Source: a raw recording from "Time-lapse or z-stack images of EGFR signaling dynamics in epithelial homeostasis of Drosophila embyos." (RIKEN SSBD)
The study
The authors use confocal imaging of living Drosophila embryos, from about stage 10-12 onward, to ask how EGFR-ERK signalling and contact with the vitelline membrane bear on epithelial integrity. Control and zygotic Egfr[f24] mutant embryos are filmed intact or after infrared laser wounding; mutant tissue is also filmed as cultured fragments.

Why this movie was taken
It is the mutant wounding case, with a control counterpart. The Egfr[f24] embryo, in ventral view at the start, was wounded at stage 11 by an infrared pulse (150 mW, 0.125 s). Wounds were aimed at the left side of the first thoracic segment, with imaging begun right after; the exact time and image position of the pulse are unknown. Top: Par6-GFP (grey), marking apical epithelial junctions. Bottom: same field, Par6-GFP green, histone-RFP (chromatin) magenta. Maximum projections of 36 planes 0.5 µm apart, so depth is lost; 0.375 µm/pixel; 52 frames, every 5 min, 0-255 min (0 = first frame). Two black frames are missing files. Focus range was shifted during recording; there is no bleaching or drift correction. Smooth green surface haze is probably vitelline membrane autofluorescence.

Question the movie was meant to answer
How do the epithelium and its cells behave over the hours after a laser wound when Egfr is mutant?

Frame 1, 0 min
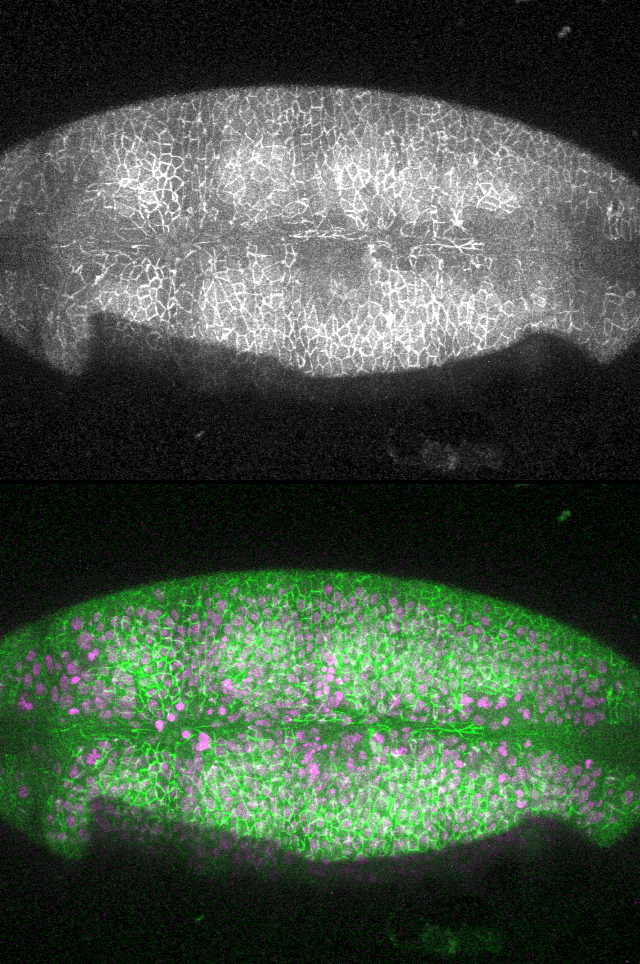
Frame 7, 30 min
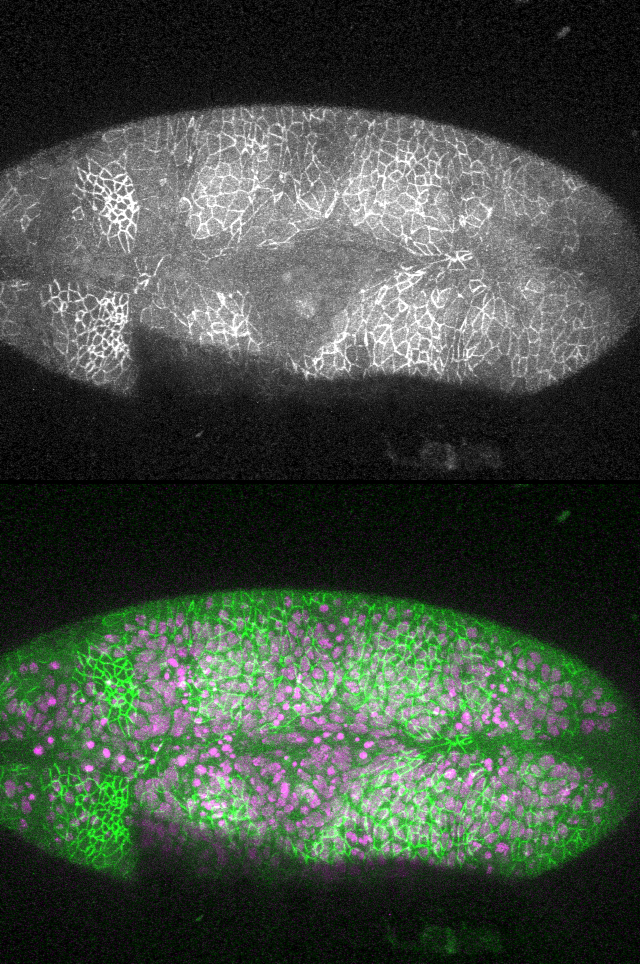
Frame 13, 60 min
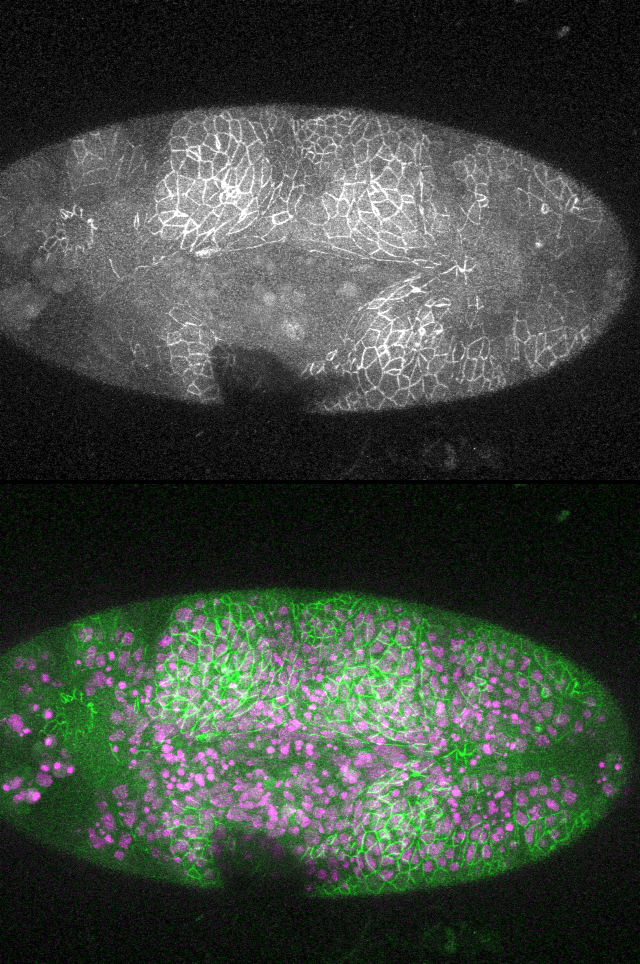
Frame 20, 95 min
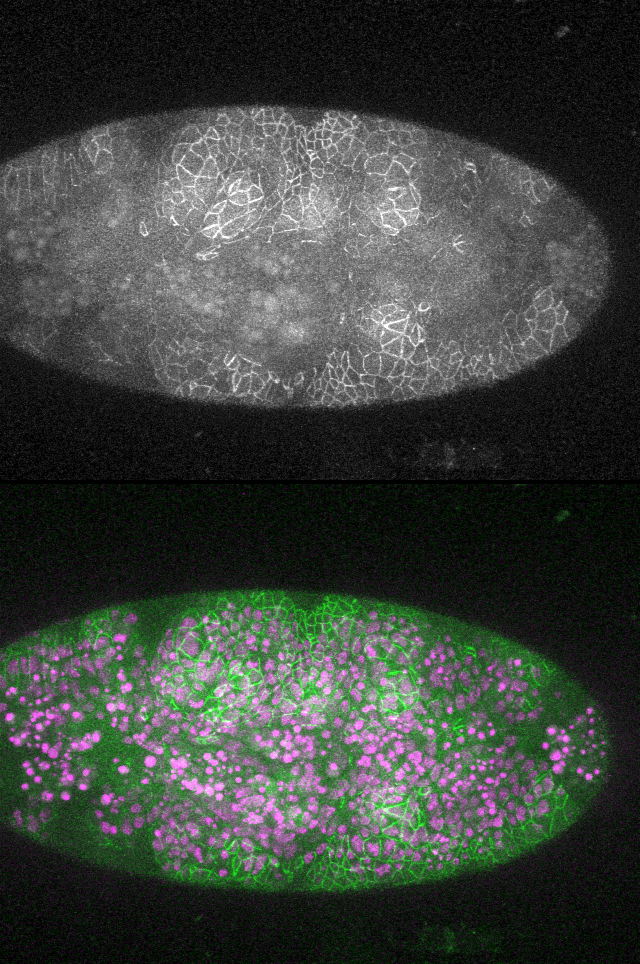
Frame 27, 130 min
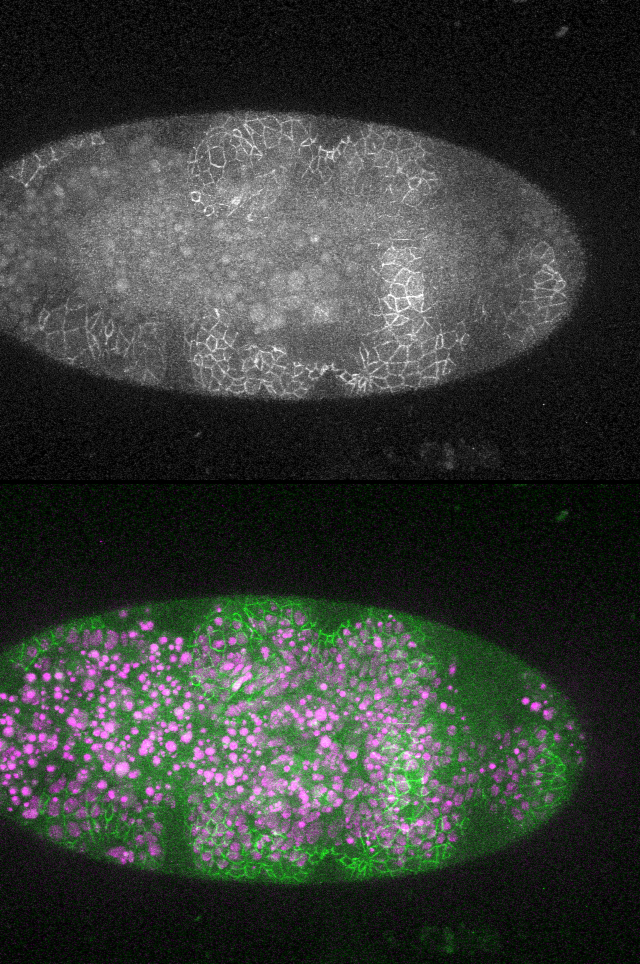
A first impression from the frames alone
A second breach opens at the constricting placodes, away from the wound. Seen: both patches tighten, one shows a bright rim around a dark centre and then fragments, and by 60-65 min their Par6 networks and neighbouring nuclei are gone, leaving a nearly nucleus-free space. Inference: programmed apical constriction may load a sheet with weakened adhesion or survival beyond its limit, so a normal invagination becomes a tear. This would make morphogenesis itself a source of wounds when Egfr is absent. Rapid sinking below the imaged depth remains possible.

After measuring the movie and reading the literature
Mutant salivary pits probably sink, not tear
In one wounded fly embryo lacking EGFR, the two patches that fold in to make the salivary glands shrank and dropped out of view between 45 and 65 minutes, which looks more like inward sinking beyond the imaged depth than a second tear, although without depth data a tear cannot be excluded.

The test that would decide this, depth planes or a side view, cannot be run: a maximum projection of an 18 µm stack could itself turn a sinking sheet into an apparent hole. What follows is the weight of evidence from two patches in one embryo.

The salivary glands begin as two flat patches of ectoderm that tighten and fold inward (established). In this Egfr mutant, 2 of 2 patches tighten, open at the centre, break into a ring and vanish by 60-65 min. The first reader saw this correctly, except that the nuclei go earlier than the junctions.

Three things favour sinking. The lower network falls from 854 to 365 µm² between 35 and 50 min and the upper from 430 to 209 µm² between 45 and 60 min; neither widens in its final loss at any of four thresholds, as a recoiling hole would be expected to (inference). Nuclei leave first: detected nuclei in the hull drop from 26 to 1 (25 to 40 min) below and from 29 to 1 (25 to 45 min) above, while the junction network is continuous. And at 45 min part of the lower pit still has a floor of small dim cells.

Other measurements cut the opposite way. The rest of that pit is blank at 45 min, and at 50 min the core is near haze with a beaded rim. One or two bright nuclei lie within the hulls. The upper hull rises between 40 and 45 min at three of four thresholds. A hole in a sinking patch is not excluded. The upper patch's last stage straddles a missing frame and a debris step suggesting a changed imaging range.

The one visible control placode also shrinks, from 405 to 44 µm² between 40 and 75 min, over few nuclei. What the control lacks is the wide nucleus-poor area: at most 67 µm², against about 1800 in the mutant. Withdrawal of the head surface from the vitelline membrane could explain it (untested). 'Away from the wound' cannot be judged: the target, T1, adjoins the placode segment.

The source paper, PMC10108703, already carries the main idea: salivary invagination opens a gap beneath the vitelline membrane, cells are extruded apically there in Egfr mutants, and invagination sensitises the epithelium to disintegration. It does not describe the placode tearing and notes no prominent Par6 or Dlg gaps.

The disappearance stands; a tear is not supported but not excluded; and morphogenesis as a source of damage without EGFR is the paper's own claim.

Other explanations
1. True breach of the placode, about 15%. For: blank upper pit at 45 min, beaded rim at 50-60 min, one or two bright nuclei within the hulls; the source paper reports apical extrusion in this pit and E-cadherin gaps. Against: no expansion of the hull during final loss, partial floor at 45 min, nuclei gone before junctions. A hole opening as the whole patch sinks would also give a shrinking hull, so it is not excluded.
2. In-place loss of Par6 from dying placode cells, about 10%. For: apoptosis in mutant placodes is reported. Against: centre-first order, no nuclei detected in the cores. Deep ones would be missed.
3. Purely a focus-range change, about 5%. For: the debris step between 50 and 60 min. Against: the lower centre darkens at 45-50 min, before the step, and thoracic junction contrast is unchanged (13.35 then 13.30).
Separate point: 'away from the wound' cannot be established. The pulse position is unknown to us, and the target, T1, adjoins the placode-bearing labial segment (established anatomy).

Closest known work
Nearest: PMC10108703, opened. Same: this allele and experiment, invaginating salivary placodes named as sites of instability, with lost membrane contact plus apoptosis as mechanism. Differs: it reports apical extrusion of cells in the pit, not a tear or loss of the whole patch. Left as new: only the order and timing of loss (nuclei, then centre, then rim) in two patches of one embryo.
PMC8612734, opened (passages). Same: hkb mutant placodes can form a widened central pit; wild-type pits are small and eccentric. Differs: not Egfr, no tear in the passages read.
PMC5338918, opened (passages). Same: Dia-CA placodes can have a huge pit, often over half the tissue. It also states that fkh mutants show early apoptosis and fail to internalise, so the reader's proposed fkh test would be confounded by cell death. Differs: not Egfr, no breach in the passages read.
PMC6089598, PMC3711039, PMC3226689: search entries only, not opened. Placode mechanics, salivary invagination, and EGFR/ERK in epithelial repair.

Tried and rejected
An automatic density threshold found only fragments of the patches, so hulls were measured in hand-set boxes, which makes areas approximate. A first control mask followed only the pit core (13-56 µm²). The hull measure was then run on the control; its boxes and threshold dependence (776, 463, 203 µm² at 0 min for three thresholds) allow comparison of trend, not absolute area. That run removed my earlier argument that the mutant patches vanish while the control persists: the control is down to 44 µm² at 75 min. Void size at 0-20 min was discarded because of the edge shadow. The refill with bright nuclei after 75 min (56 at 70 min, 85 at 75 min) was not used as proof of later extrusion, because outline and red level also step at 75 min. Control start stage is not matched to the mutant's.

